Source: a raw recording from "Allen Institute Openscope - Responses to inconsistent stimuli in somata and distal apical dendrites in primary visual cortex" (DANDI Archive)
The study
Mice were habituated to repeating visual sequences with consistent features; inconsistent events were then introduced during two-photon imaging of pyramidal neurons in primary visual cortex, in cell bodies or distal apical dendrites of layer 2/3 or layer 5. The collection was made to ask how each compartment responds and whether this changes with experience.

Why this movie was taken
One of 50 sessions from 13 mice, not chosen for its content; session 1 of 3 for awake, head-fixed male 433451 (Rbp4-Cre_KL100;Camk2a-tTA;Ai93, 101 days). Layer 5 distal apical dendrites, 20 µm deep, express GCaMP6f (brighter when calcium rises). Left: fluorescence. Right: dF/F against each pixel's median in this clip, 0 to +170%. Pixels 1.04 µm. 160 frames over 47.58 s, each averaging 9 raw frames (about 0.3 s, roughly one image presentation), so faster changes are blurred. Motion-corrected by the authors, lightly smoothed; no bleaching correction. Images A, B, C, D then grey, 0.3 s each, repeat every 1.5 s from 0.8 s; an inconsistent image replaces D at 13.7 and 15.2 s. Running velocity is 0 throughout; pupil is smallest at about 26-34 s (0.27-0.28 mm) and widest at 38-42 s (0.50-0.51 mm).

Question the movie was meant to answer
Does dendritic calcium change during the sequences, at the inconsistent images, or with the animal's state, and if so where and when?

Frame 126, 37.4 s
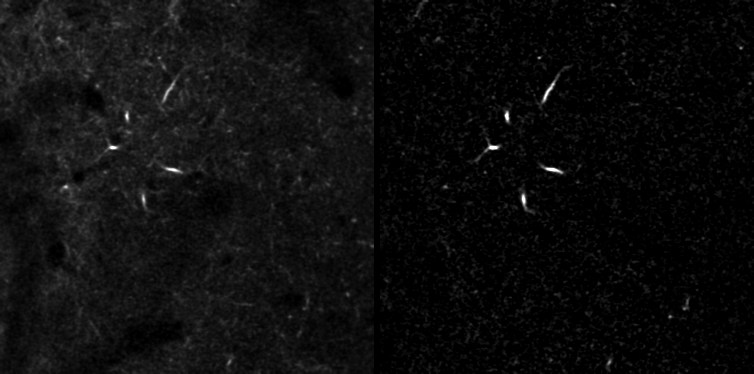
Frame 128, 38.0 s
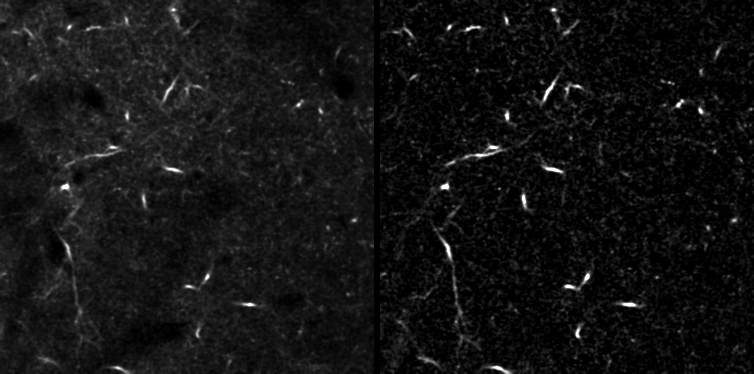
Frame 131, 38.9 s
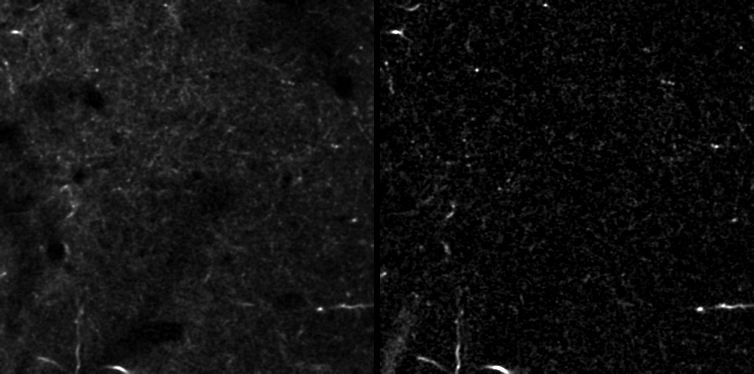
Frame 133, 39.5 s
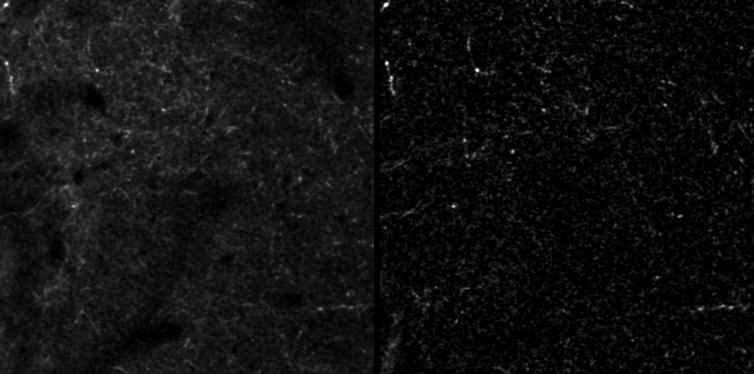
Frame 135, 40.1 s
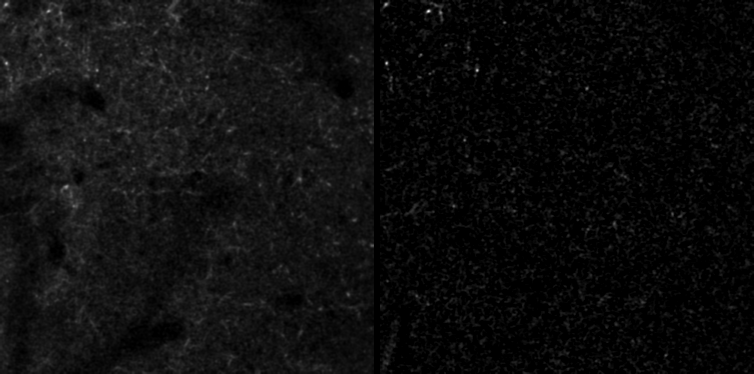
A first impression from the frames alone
Thin beaded processes stay or return active for seconds during the wide-pupil period, unlike the brief thick branches. The left-edge beads are bright at 38.9-39.5 s, fainter at 40.1 s, strong again at 41.9 s and just visible at 43.4 s. A dotted chain left of centre is visible at 39.2-39.5 s and again, longer and clearer, at 41.9 s. Thick branches mostly clear within about 1 s. The beaded form suggests layer 5 axon collaterals in layer 1, or thin varicose dendrites, receiving repeated drive in the aroused state. A focus shift at 39.5 s may have helped reveal some threads, but return at 41.9 s beside crisp, familiar branches argues against focus as the full cause. One dilation only.

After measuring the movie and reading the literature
Slow beaded fibres, probably axons, among dendrites
In one spell of wide pupil, eleven tiny bead-like spots scattered over a mouse's visual cortex lit up together twice and, after the second flash, faded much more slowly than the dendrite pieces around them, which suggests, without proving it, that this dendrite recording also contains signals from an axon.

The tests that would prove an axon (tracing in a z-stack, an axonal marker, 30 Hz and full-session traces) cannot be run on this clip. What follows is one event, 11 beads, one mouse.

Most calcium events here are short flashes of thick branch segments. The observation singled out thin beaded processes that stayed on or came back while the pupil was wide. The pixels bear this out. Beads at the left edge, isolated beads and a loose vertical chain are dark for 37 s, rise together at about 37.5 s, peak at about 39.3 and 41.6 s and fade over several seconds. The three brightest, up to about 160 um apart, follow almost one curve (r 0.96-0.98); all 11 were uncorrelated before. That fits one cell, or few, though beads were partly selected by correlation.

Return is not the difference: 15 sites, mostly branches, also fire in both bursts. Fading is. After the second burst 6 of 6 bead sites still hold 0.44-0.67 of their peak 0.6-0.9 s later, while 21 of 21 other sites hold under 0.3. After the first burst the groups overlap, and 8 of 88 other sites are as slow. Small size alone does not make a site slow.

Could the processing have made this? Averaging nine frames blurs both groups alike, and the bead-branch ordering survives coarser binning. Smoothing broadens the beads, so calibre is not measured. Motion is under half a pixel. A slight focus or diffuse change coincides, but is greatest when branches, not beads, peak. The excerpt is the main limit: it contains one strong dilation.

In session 3 of the same mouse, two slow sites belong to long strings of beads crossing the field. They fire around the largest dilation but also 15-30 s later at moderate pupil. In session 2 one slow site is active at small pupil and none at the dilation. Two other mice show no comparable set, one of them running with a wide pupil throughout; those movies are dimmer.

I think these are axonal boutons (about 65%), perhaps layer 5 collaterals. The arousal link is only suggestive. Slow fading could be continued firing or slow clearance; neither was tested.

In the passages read, the source papers treat layer 1 ROIs as dendrites and do not discuss axons. The nearest opened result is arousal-tracking cholinergic and noradrenergic axons in layer 1; axonal contamination of tuft imaging is a stated concern. What remains is a caution: some ROIs in this dendritic plane may be axons.

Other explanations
1. Thin varicose dendrites or spines of one layer 5 cell with prolonged activity: about 22%. For: paper labels the plane dendrites; dense labelling; a few branch sites also decay slowly in the first burst, e.g. (15,32), 0.51 of peak. Against: second burst, 21 of 21 non-bead sites fast; dark gaps; two-burst branches correlate only 0.35-0.65 with beads. Not excluded without a z-stack.
2. Focus shift exposing threads: about 5% as main cause. For: quiet-pixel similarity falls in the same seconds in all five regions measured, and around (97,70) from 0.87 to 0.78-0.82 at frames 140-143. Against: the fall is greatest at frames 128-130, when branches peak; the lateral offset of 0.3 px persists while beads fade; beads dim between bursts, and crisp branches show beside them at 141.
3. Labelled fibres from outside local layer 5, or off-target labelled cells: about 8%. Not separable here. Cholinergic or noradrenergic axons are unlikely in Rbp4-Cre;Camk2a-tTA tissue (inference).
4. Indicator saturation or buffering in small compartments: alternative for the kinetics only.

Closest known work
Nearest opened: PMC5105162 (passages): cholinergic and noradrenergic axons in layer 1 of V1 and A1 follow pupil, cholinergic ones sustained in long dilations. Same: layer 1 axons, seconds-long, at dilation. Differs: other cell types, GCaMP6s. Left as new here: only a candidate example in an Rbp4-Cre line, with kinetics compared to neighbouring branches in the same frames.
PMC6974354 (passages): V1 layer 5 tuft calcium is tuft-wide; warns that axons or dendrites of other labelled cells can be mistaken for local dendritic signals.
PMC10238096 (passages): cholinergic and noradrenergic axons follow pupil across dorsal cortex.
PMC6664352 (passages): larger calcium signals at boutons than flanking axon; presynaptic single-spike tau about 60 ms.
PMC12121936 (passages): method for axon/dendrite ROI selection and grouping.
PMC4948842 (passages): bouton calcium clearance in cortical axons, cultured neurons.
PMC6086213 (abstract only): layer 5 axon boutons in layer 1 of motor cortex; structural.

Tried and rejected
Punctate-versus-elongated split: no general duration difference (main mean FWHM 0.53 v 0.58 s). Same beads in 902 and 905 after registration (3-4 px shifts, correlation 0.75, 0.66): (97,70) silent in both (max z 4.2, 5.4); brightest edge bead outside the field; the z of 33 near (73,206) in 905 is only about 13 grey levels. Pupil correlation uses 2 s bins and one or two episodes, so circular-shift fractions (0, 0.02, 0, 0.86) are not treated as significance. Averaging check: in 0.6 s bins, time above 30% of peak stays 4.2-4.8 s for 3 of 3 beads and 2.4 s for the 2 two-burst branches. rec_15962800 not opened; no image-locking test.

